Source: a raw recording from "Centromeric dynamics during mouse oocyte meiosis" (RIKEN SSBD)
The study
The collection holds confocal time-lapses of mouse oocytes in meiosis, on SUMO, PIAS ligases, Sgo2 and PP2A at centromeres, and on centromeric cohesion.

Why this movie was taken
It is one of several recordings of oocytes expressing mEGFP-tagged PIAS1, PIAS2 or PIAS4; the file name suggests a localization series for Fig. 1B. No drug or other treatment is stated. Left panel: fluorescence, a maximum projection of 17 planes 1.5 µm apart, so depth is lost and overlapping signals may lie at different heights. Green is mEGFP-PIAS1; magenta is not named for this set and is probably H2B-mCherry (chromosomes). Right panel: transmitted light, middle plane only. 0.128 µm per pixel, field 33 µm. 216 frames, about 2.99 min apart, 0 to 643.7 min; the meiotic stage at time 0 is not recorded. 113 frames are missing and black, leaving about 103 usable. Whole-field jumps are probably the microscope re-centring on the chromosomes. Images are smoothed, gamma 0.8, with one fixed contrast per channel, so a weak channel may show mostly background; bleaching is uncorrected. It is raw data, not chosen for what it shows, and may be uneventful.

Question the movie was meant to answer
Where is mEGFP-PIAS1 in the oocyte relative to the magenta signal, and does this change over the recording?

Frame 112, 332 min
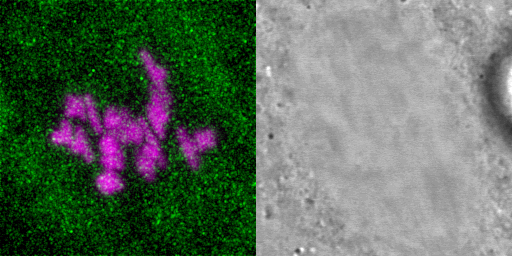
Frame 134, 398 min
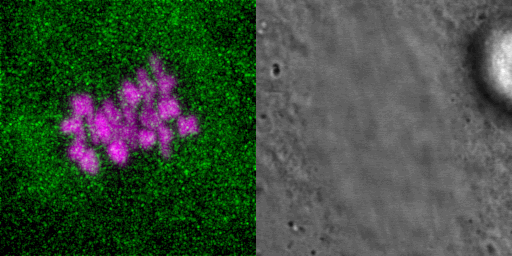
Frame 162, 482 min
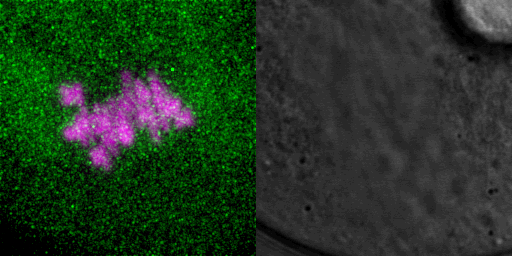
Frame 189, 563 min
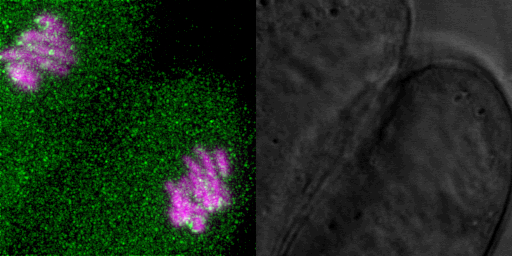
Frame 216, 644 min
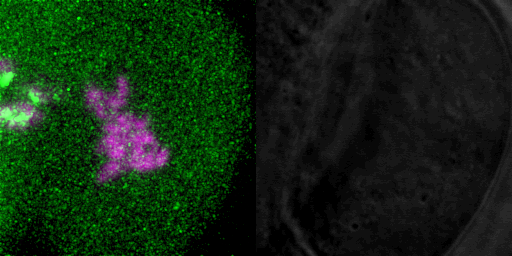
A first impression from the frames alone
PIAS1 joins the chromosomes as persistent foci only as the homologs separate. Seen: from 54 to about 425 min mEGFP-PIAS1 is no stronger over the bivalents than beside them. From about 539-545 min foci appear on both sets and persist to 563 min, with signal about 1.5-1.7 times that beside the chromosomes. A second PIAS1 oocyte shows the same sequence, and one that kept its plate does not. Known: PIAS1 is a SUMO E3 ligase, and CDK1 activity falls at anaphase. Inference: a drop in CDK1 phosphorylation, or the exposure of sites by separase cleavage of arm cohesin, may permit binding. Many early foci lie on the poleward side, where leading centromeres should be, so PIAS1 could act on centromeric cohesion that must survive to meiosis II. The protein is tagged and expressed from outside, and its cytoplasmic level had been rising.

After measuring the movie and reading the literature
PIAS1 gathers on chromosomes around egg's first division
In both of the two dividing mouse eggs we measured, a tagged SUMO ligase, PIAS1, gathers on the chromosomes as bright dots during the first division, and in one of the two the dots begin about 50 minutes before the chromosomes part.

Several tests that the interpretation needs cannot be run: these files hold no centromere marker, no mEGFP-only oocyte and no change to CDK1 or separase. The cause and exact site of PIAS1 binding are therefore untested.

What is seen: PIAS1, a ligase that attaches SUMO, fills the nucleus at first and disperses when the envelope breaks down. In the main movie it is no more concentrated on chromosomes than beside them from 51 to about 470 min. As homologs separate, dots appear on both sets: density rises from 1.1 to 3.3 per 1000 pixels between frames 179 and 189 against 0.2-1.2 beside them, and chromosome signal reaches 1.64 times that beside them. The second dividing oocyte, L11, also gains dots, making 2 of 2. The one oocyte that kept its plate over the same hours gained none.

The word 'only' fails in 1 of 2. In L11 dots are plain on intact bivalents from about frame 160, some 50 minutes before separation. The main movie shows only a diffuse early rise. In L11 separase opening the arms is thus unlikely to be the first trigger; in the main movie it stays possible. A gradual change such as falling CDK1 fits the early start, but dots persist in L11 for over two hours after separation, which speaks against CDK1 alone.

The dots lie poleward more than chance in 6 of 8 main frames at p<0.01 and in 3 of 7 L11 frames at that level (6 of 7 at p<0.05), from two cells. This suits centromeres without proving them.

Other evidence against a clean story: L11 also has chromosome peaks and ratios above background at 51-111 min, and a weak excess later, when its cytoplasm is near the display floor. PIAS4 has the same floor problem, so comparison with other ligases is weak. Rising expression may contribute, although cytoplasmic signal in the main movie was flat while dots appeared.

Could the processing have made this? Maximum projection hides depth, so a dot over a chromosome may lie above it, and poleward position is two-dimensional. Projection noise affects the ring equally and shows no rise. Smoothing, gamma and contrast fixed per movie prevent comparing absolute levels between movies; black frames limit timing in both Fig. 1B cells.

The biology is very probably not new. The record matches Ding and colleagues 2018, which I could not open. The nearest paper opened, PMC12436617, says they found PIAS to be required for pericentromeric cohesin after anaphase I. What may remain is the early start, in one oocyte.

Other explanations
1) Separase exposing sites by cleaving arm cohesin: against, foci on intact bivalents about 50 min before separation in 1 of 2 dividing oocytes; not excluded for the main movie, whose clear foci follow separation, nor as an amplifier. About 15%.
2) Rising expression crossing a detection threshold: for, cytoplasmic green rises through metaphase in the main movie, and in L11 from about 5 to 15-29. Against, the main ring stays about 55-71 from 440 to 600 min while foci appear, and the held oocyte shows no rise. Contrast differs between movies, so expression cannot be matched; one control only. About 20%, more likely a partial share in L11.
3) Chromosome compaction or magenta bleed-through: against, green-magenta correlation within the mask is 0-0.28, foci mark only part of the chromosomes, and the main and held plates show none. It may explain the low ratios of 1.1-1.4 in early L11 and some PIAS4 signal. For anaphase foci, under 5%.
4) Projection noise: against, the matched ring has 0.05-1.2 peaks per 1000 px against 2-5. Under 3%.
5) Tag or overexpression artefact: not testable; no mEGFP-only movie.

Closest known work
Nearest paper opened: PMC12436617 (passages read): same cell and stage; reports, citing Ding 2018, that PIAS/SUMO is required for pericentromeric cohesin maintenance after anaphase I; no PIAS1 localisation in those passages. Left beyond it: the time course of PIAS1 foci, which the unread Ding 2018 very probably contains, and the start before separation in one oocyte.
Ding et al. 2018 (no PMC copy found, NOT opened): probable source of these movies.
PMC6679583 (passages read): C. elegans oocytes; SUMO rises after anaphase onset and PIAS orthologue GEI-17 has a similar pattern, but in the ring domain and central spindle, not at poleward chromosome foci.
PMC9194678 (passages read): SUMO at pericentromeric heterochromatin and around chromosomes in mouse oocytes; cites Ding; no PIAS1 time course in those passages.
PMC11496499 (passages read): SUMO-2/3 with Aurora-B in mouse oocytes; no PIAS1 localisation in the passages read.
PMC5222697, PMC4268692: abstracts only, PIAS in worm meiosis and mitosis.
PMC8629431 (passages read, no PIAS in them); PMC9656630 (searched, no match); PMC7617652 and PMC8013787 (passages read, no SUMO or PIAS in them).

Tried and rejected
A mask/ring mean ratio under-reports foci and keeps display gamma; replaced by linearised values and peak density. A connected-area count was not area-matched. 'Separation is needed for foci' was rejected on L11 (1 of 2). 'All PIAS proteins arrive only at anaphase' is not supported: PIAS4 L8 has 4.7-9.8 and PIAS2 L3 2.7-6.4 peaks per 1000 px from 58 to about 540 min, ring 0.2-0.7; but PIAS4's cytoplasm is near the display floor (6-15), so bleed-through is not excluded, and PIAS2 L3 shows membrane changes from about f200. In my first draft I said that the polar body's chromosomes lose PIAS1 while the egg's keep it in two oocytes: withdrawn. In L11 the upper (polar-body) set looks dimmer (a check picture) but was not measured separately after f186; in the main movie I did not establish which set is which. Not run: a separate intensity track for each set after telophase, a test of whether individual foci can be followed from frame to frame ('persistent' means present in successive usable frames, not the same dots tracked), and a poleward test on bivalents before separation.

